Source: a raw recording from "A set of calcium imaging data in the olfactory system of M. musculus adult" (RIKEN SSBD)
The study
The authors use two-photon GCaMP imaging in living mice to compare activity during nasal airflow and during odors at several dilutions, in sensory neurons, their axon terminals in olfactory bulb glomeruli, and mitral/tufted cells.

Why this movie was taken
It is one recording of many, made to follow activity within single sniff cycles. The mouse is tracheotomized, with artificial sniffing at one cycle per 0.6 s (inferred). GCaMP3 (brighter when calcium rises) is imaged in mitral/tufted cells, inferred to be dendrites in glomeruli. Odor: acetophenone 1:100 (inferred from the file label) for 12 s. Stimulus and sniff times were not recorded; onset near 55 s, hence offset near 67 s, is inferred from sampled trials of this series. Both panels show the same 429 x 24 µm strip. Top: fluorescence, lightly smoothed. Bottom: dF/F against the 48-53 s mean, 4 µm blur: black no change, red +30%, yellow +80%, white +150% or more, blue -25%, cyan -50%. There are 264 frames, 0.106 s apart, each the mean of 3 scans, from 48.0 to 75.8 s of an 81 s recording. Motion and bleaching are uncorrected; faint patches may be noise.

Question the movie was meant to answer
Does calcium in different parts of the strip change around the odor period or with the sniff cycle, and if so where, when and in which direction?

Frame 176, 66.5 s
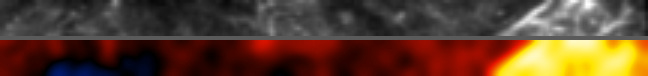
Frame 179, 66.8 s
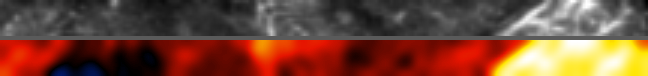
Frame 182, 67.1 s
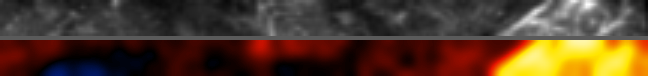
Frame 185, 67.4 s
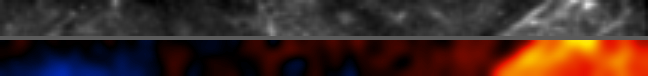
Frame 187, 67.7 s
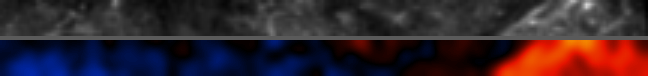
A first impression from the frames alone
Fast sniff falls and the post-odor deficit may share one no-input calcium floor. Notes 10-12 give falls at the extreme opposite end of about +26 to +9% in 0.3 s and +28 to +13% in 0.2 s. Decay to zero would need a time constant near 0.26-0.28 s, half the 0.55 s measured in the strong stretch. After odor this end sinks to about -12 to -15%. Decay toward that floor gives about 0.45-0.5 s, close to 0.55 s. The same floor and decay would also give a pre-odor swing of roughly the observed 5-8%. The 'zero' baseline would then hold airflow-driven calcium, and the deficit would show its absence, with no need for inhibition or rhythmic focus motion. This is my calculation from a few approximate values.

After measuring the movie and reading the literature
Post-odor dimming goes with weaker sniff responses
After the odor ends, the left and middle of this mouse olfactory-bulb strip become dimmer than before it while the small brightening at each air sniff also shrinks but never stops, so the 'zero' level may already contain sniff-driven calcium, although a general drop in calcium read by a non-linear sensor could look the same.

No airflow-stop movie, sensory-axon movie or indicator calibration was available, so the no-input floor remains inferred. The evidence is four recordings of one strip.

The question is whether the falls between sniffs and the dimming after odor are one thing: calcium draining towards a level hidden below the pre-odor 'zero'. The arithmetic holds in 4 of 4 recordings at the left end. Decay towards zero needs 0.27-0.28 s; decay towards the post-odor level needs 0.46-0.56 s, near the 0.37-0.48 s seen at odor offset there and the 0.40-0.57 s of the strong stretch. But the falls are nearly straight, locate no asymptote, and fit almost equally well either way.

A better test is whether input disappears. It does not. In 12 of 12 left, dark and mid traces the 1.67 Hz rhythm continues after odor at the same phase, at 0.51-0.73 of its earlier size overall and 0.26-0.66 in the first window; the grey panel agrees, so colour compression is not the cause. Mean and rhythm fall and recover together (r 0.78-0.97). A straight line to zero rhythm lies below the post-odor minimum in 12 of 12.

Space agrees, with limits. In 12 of 12 recording pairs, columns that tracked sniffs most before odor dim most after it, with odor response removed (partial r -0.76 to -0.91) and in absolute brightness (-0.47 to -0.90). Against this, the rhythm weakens in 96 of 96 bins, deficit or not; the strong stretch fails the line test (0 of 4); middle-right shows no consistent link after odor; and columns 27-53 dip 6-9% with little rhythm.

One rival gained ground on recheck. If the indicator is supralinear, a general fall in calcium with unchanged sniff input also shrinks the rhythm. That curve fits better in 6 of 12 traces and worse in 6, and puts the left floor at -12 to -16%, close to the observed minimum. The simulation in a check excludes subtractive inhibition only for a linear indicator.

So the reader's shared floor is workable and 'zero' may well contain sniff-driven calcium. The claim that input is absent after odor is wrong; whether the minimum is the floor depends on the indicator; inhibition is not excluded. Lateral motion, bleaching, scan averaging and blur do not explain the joint change; blood volume and focus were not measured.

Nearest opened paper: PMC13116878, where blocking a nostril lowers basal glomerular calcium. What remains is the seconds-long joint loss of rhythm and baseline after odor, possibly already in Iwata et al. 2017, cited in a check and unreadable here.

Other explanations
1. Tonic fall in calcium (inhibition, or loss of steady input) read by a supralinear indicator, about 25%. For: if fluorescence rises as calcium to the power 2-2.3 (assumed), a 13% drop from 16-20% above floor predicts a rhythm ratio of 0.39-0.59 with unchanged sniff input, as seen; this curve fits better than the line in 6 of 12 traces and worse in 6. It puts the left floor at -12 to -16%, close to the minimum. Against: the fitted input at the left falls to 0.1-0.4 in the first two sniffs, but that itself assumes linearity. My earlier simulation against tonic inhibition (ratio 0.9-1.1) excludes it only for a linear indicator.
2. Inhibition scaling down sniff responses: not separable from sensory adaptation; included in the best explanation.
3. Airflow weaker or paused at valve switching, about 5% overall: possible for the first 1-2 sniffs; against, recovery over about 8 s and unchanged phase.
4. Blood-volume darkening, about 5%: no direct signal; simple dimming by 13% would cut the rhythm by about 13%, not 27-49%.
5. Bleaching, under 2%: deficit partly recovers. Lateral motion: means <= 0.2 px, rhythm <= 0.018 px; axial motion not measurable, about 3%.
6. Colour display compressing negative values: rejected, grey panel gives equal or stronger rhythm loss and colour/grey slopes are similar below and above zero.

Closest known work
Nearest opened: PMC13116878 (passages): in awake mice plugging a nostril lowers basal glomerular calcium, so baseline is partly airflow-driven. Same: sniff/airflow part of baseline. Differs: awake, ratio sensor, minutes. Left as new: only the joint fall and recovery of rhythm and baseline over seconds after one odor, in one strip.
PMC4585128 (passages): 30 s odor lowers later glomerular odor responses to about 70% at 1 min, attributed to the periphery. Same: lower responsiveness after odor. Differs: tests odor, over minutes; no baseline deficit in passages read.
PMC6597857 (passages): artificial inhalation at 0.25 Hz; clean-air responses in 22 of 231 superficial tufted and 0 of 89 mitral cells. Differs: slow sniffing; no post-odor deficit in passages read.
PMC11908152 (passages): odor-evoked mitral/tufted glomerular suppression ascribed to inhibition; supports a rival.
PMC8474650 (abstract only): bulb contributes to adaptation. PMC10904487 (opened, no match).

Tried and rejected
Free-asymptote fits to single-phase falls: not identifiable. Mean-rhythm line within odor alone: intercept undetermined (+25 to -91% in left and mid), so the odor period does not independently confirm the floor. Strong stretch as floor test: fails, 0 of 4 intercepts below the minimum, pre + post r 0.00-0.78, with little pre-odor rhythm and colour clipping in main. Linear-indicator simulation as proof against tonic inhibition: withdrawn after a check. Percentages are display values: grey-panel deficits are larger because a black level is removed (left minimum -14 to -27%); grey intercepts are below the minimum in 12 of 12 traces. Processing: 3-scan averaging and the 4 um blur reduce the rhythm equally before and after odor, so they cannot create the change; dividing by a 48-53 s mean defines zero but cannot make mean and rhythm fall together; the 75.8 s end of the excerpt hides full recovery.

